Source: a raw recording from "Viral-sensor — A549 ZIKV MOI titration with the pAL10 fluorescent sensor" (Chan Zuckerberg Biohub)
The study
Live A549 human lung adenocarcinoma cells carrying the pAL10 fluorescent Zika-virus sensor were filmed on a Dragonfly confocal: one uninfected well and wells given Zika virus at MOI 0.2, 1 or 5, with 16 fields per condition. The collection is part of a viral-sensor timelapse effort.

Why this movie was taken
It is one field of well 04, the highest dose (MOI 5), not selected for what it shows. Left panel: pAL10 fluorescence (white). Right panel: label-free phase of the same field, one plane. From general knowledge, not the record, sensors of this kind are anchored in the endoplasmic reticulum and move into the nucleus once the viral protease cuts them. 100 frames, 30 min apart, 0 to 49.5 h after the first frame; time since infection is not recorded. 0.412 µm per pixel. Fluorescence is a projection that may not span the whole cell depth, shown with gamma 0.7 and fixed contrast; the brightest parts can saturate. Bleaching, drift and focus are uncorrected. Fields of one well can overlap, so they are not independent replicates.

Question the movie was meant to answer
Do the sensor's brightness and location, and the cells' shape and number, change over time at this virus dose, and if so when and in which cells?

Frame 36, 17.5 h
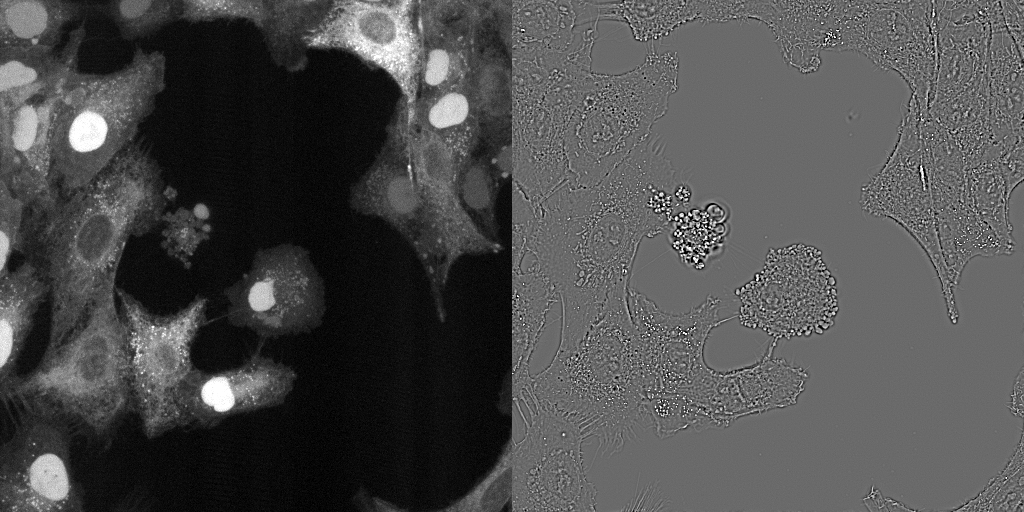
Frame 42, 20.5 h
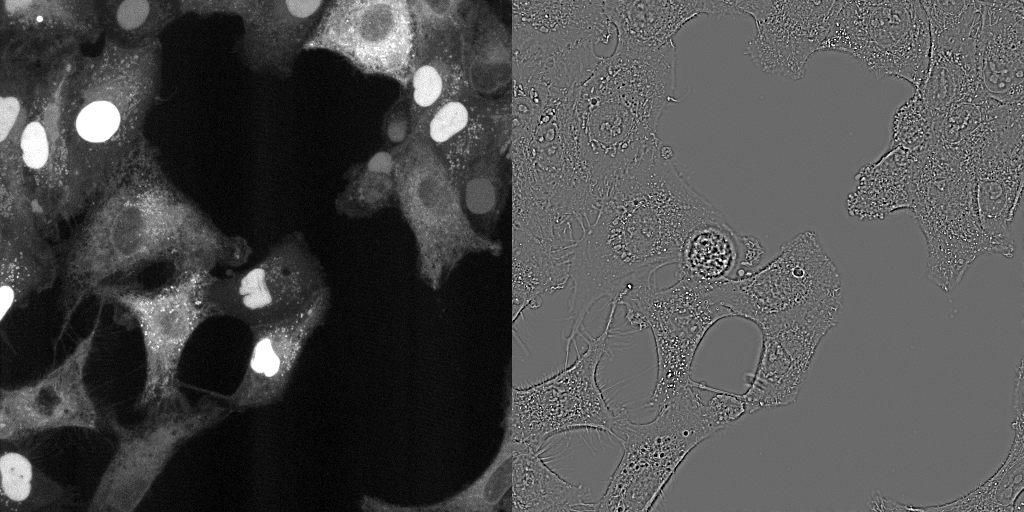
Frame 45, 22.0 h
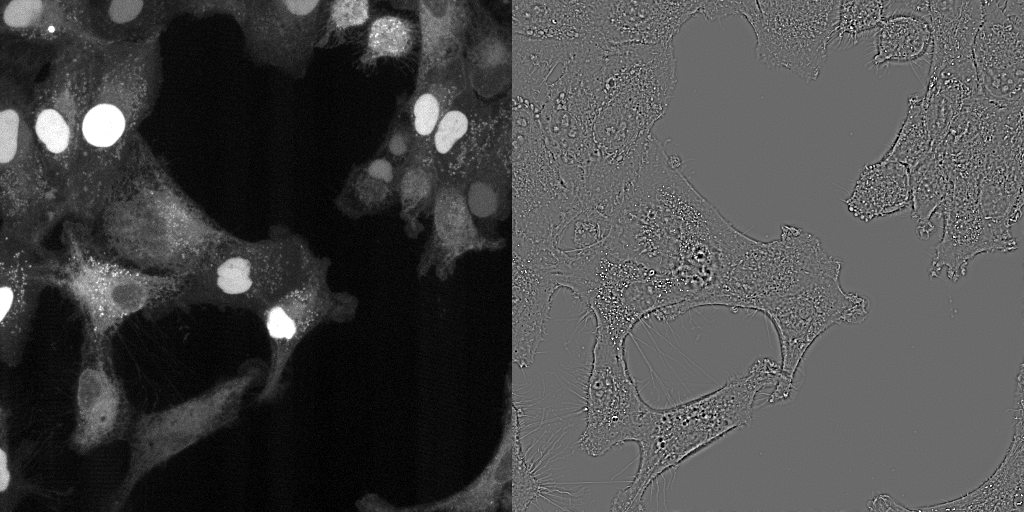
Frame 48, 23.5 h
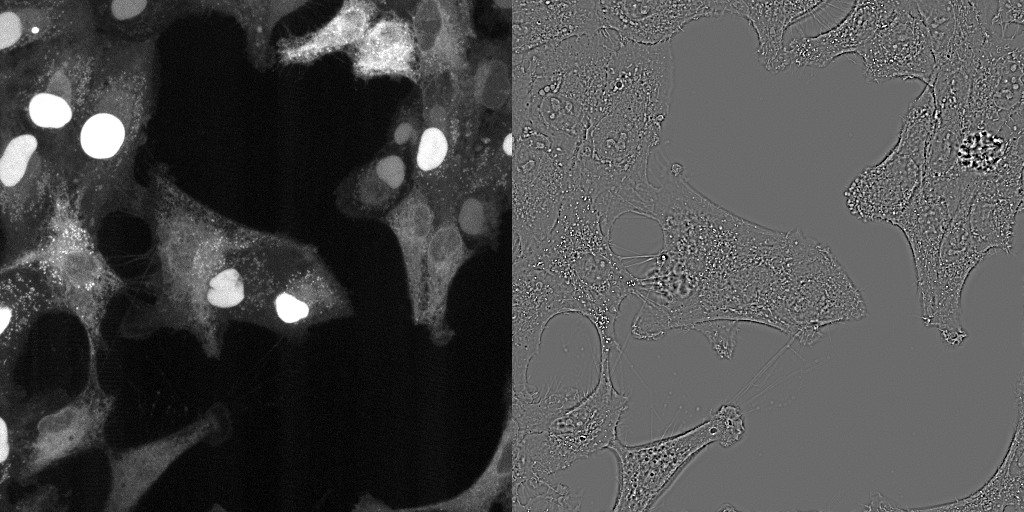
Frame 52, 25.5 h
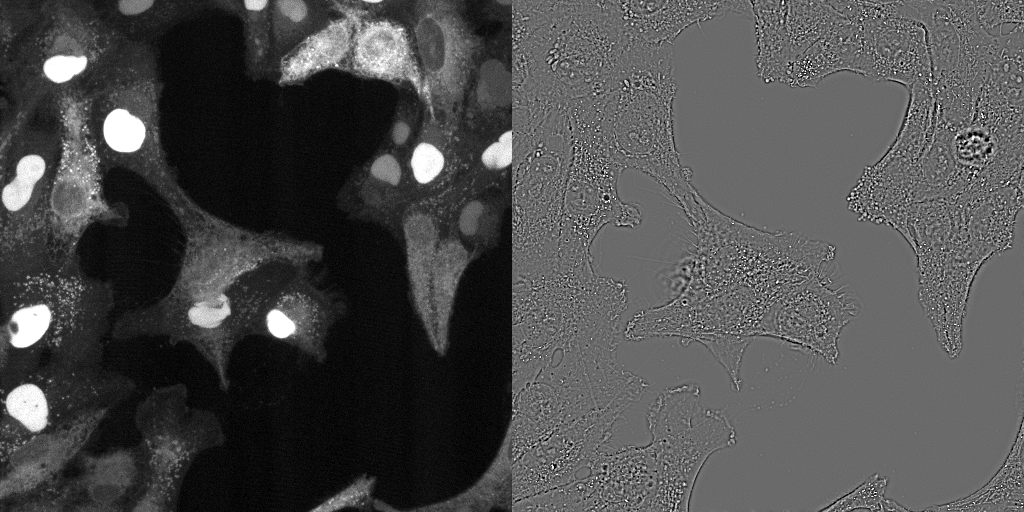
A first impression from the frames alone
An uncleaved cell seems to carry an infected corpse for many hours and through its own mitosis without switching. The dead sister's fragments become a round granular body at 20.5-21 h, then a granular cluster. In phase that cluster stays next to or over the central holdout from 23.5 to 30.5 h, is at the division site at 31.0 h, and travels with the upper daughter to about 36.5 h. That daughter stays rimmed and uncleaved. If the corpse was engulfed, uptake of a sensor-cleaving cell did not produce visible protease activity in the eater. If it was only stuck on top, it is a tracer of the cell surface. Engulfed viral material could in principle also prime an antiviral state, but this is speculation.

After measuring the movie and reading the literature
Unswitched cell drags a dead neighbour through division
In one cell of one movie, the remains of a dying neighbour, probably infected, moved with a cell whose virus sensor stayed off, through its division, but they appeared to hang outside that cell rather than be eaten, and debris also travels with cells in an uninfected well.

What cannot be tested comes first: without depth stacks, a corpse label or a stain for virus, uptake, infection of the corpse and antiviral priming all stay unproven. This is one corpse, one carrier and one division.

A spindle-shaped A549 cell whose sensor had filled its nucleus (N/C 1.33-1.41) blebbed apart at 17-17.5 h, rounded at 20 h and became a granular cluster. The cluster stayed with a neighbour whose sensor remained cytoplasmic. Hand-seeded tracking gives a median step of about 3 µm; an unseeded tracker agrees in 33 of 36 frames forward and 30 of 30 backward. The track is firm from 20 to 36 h. The neighbour divided at 31.0 h and the cluster was afterwards near the upper daughter. Mother and daughters never looked switched: nuclear grey 56-99 against medians of 227-251, both daughters still rimmed at 49.5 h, with a gap at 23.5-27 h when the mother's nucleus is hard to see. The observation holds.

Being eaten is not the best account of the period to 32 h. In 16 of 36 frames (10 or 17 at other thresholds) the cluster overhangs bare background, and phase shows the cell edge running beneath it. At division only 5% of its disc lies over cell (24% at a looser threshold, 57% at the loosest), outside both rounded daughters and beside retraction fibres. Until 32.5 h it is more blurred than fresh corpses (0.83-1.37 against 1.47-1.75). I put adhesion at about 80%.

Evidence the other way: in 17 of 36 frames it lies almost wholly over cell; its own fluorescence disappears at about 19.5 h; a faint glow covers it at 28-30 h; and after 33 h it is in focus again (1.60-1.83) and fading. From 32.5 h uptake is open. At 32-33 h it sits at the border with another cell, and it then moves from 71 to 22 px from the daughter's nucleus, so carrying is not rigid. The projection may miss a raised cup and so exaggerate overhang.

Debris carrying itself is ordinary. One cluster in an uninfected field did the same for 19.5 h, overhanging in 10 of 40 frames, and one in another MOI 5 field for 22 h, overhanging in 8 of 45 (1 at the looser threshold). Neither was followed through division.

The nearest paper opened, PMC5743670, reviews uptake of dying infected cells; the record has no paper. What remains new is one anecdote: about 16 h beside a sensor-positive corpse did not visibly switch this lineage, for reasons unknown.

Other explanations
Whole-corpse engulfment before mitosis (about 5%): for, full overlap at 21.5-23 h and loss of corpse fluorescence; against, later overhang and position at division. Partial uptake or cup before 32 h (about 10%): for, faint diffuse glow over the cluster at 28-30 h, which may also be residual corpse fluorescence or out-of-focus light; against, near-dark at division. Several clusters or mistaken identity (about 5%): against, unseeded tracking agrees in 33/36 and 30/30 frames. Separate question, after 32.5 h: uptake by the upper daughter is open (about 30-40%, judgement). At 32-33 h the cluster lies at the border of the daughter and a dim neighbour, and its distance to the daughter's nucleus falls from 68-71 to 22 px by 35.5 h, so it is not rigidly fixed and the carrier is ambiguous for about an hour. Antiviral priming (under 3%): untested; unswitched cells are seen in other MOI 5 fields, corpse contact uncounted.

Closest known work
Nearest opened: PMC5743670 (passages read), review of efferocytosis of pathogen-infected cells; epithelial non-professional phagocytes take up dying cells, uncleared ones become necrotic-like, and viral work is called limited. Same: dying infected cell and neighbour. Differs: about uptake; no tracking through division in passages read. Left as new: only this one anecdote of debris apparently carried outside through a division by an unswitched lineage. PMC9640912 (opened at passages): ER-anchored protease reporter moving to the nucleus, dengue in U2OS; same sensor principle, no corpse carriage in passages read. PMC5712531 (abstract only): epithelial phagocytes in the fly ovary. PMC8459961 (abstract only): phosphatidylserine receptors in debris clearance and virus entry. Checks found no report of this event; the search covers titles and abstracts only.

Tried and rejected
Comparing cluster blur with living cell (1.7-3.0) was rejected as a focus test: fresh, sharp corpses also read only 1.47-1.75, so those are now the reference and the gap is smaller. Low-threshold footprint (bg+8: 0.94-1.00 at 28-30 h) goes against the overhang; a faint diffuse glow explains it at least partly. The single 8-9 µm distance was narrowed: at bg+18 it is 7 px (3 µm). N/C of switched nuclei was unreliable (1.00-13.5; ring falls on large bright nuclei), so nuclear grey was used, though those nuclei are selected as bright and near saturation. ARTEFACT: the fluorescence is a projection that may miss the top of a cell, so a raised cup could look dark and fake an overhang; phase is one plane, so focus drift could mimic the blur returning. Phase independently shows the cell edge running under the cluster. Gamma and fixed contrast cannot create the track. Every frame was available, so excerpting is not a cause. Phagosome in mitosis as a positive control: no such case found, so that expectation is untested here.

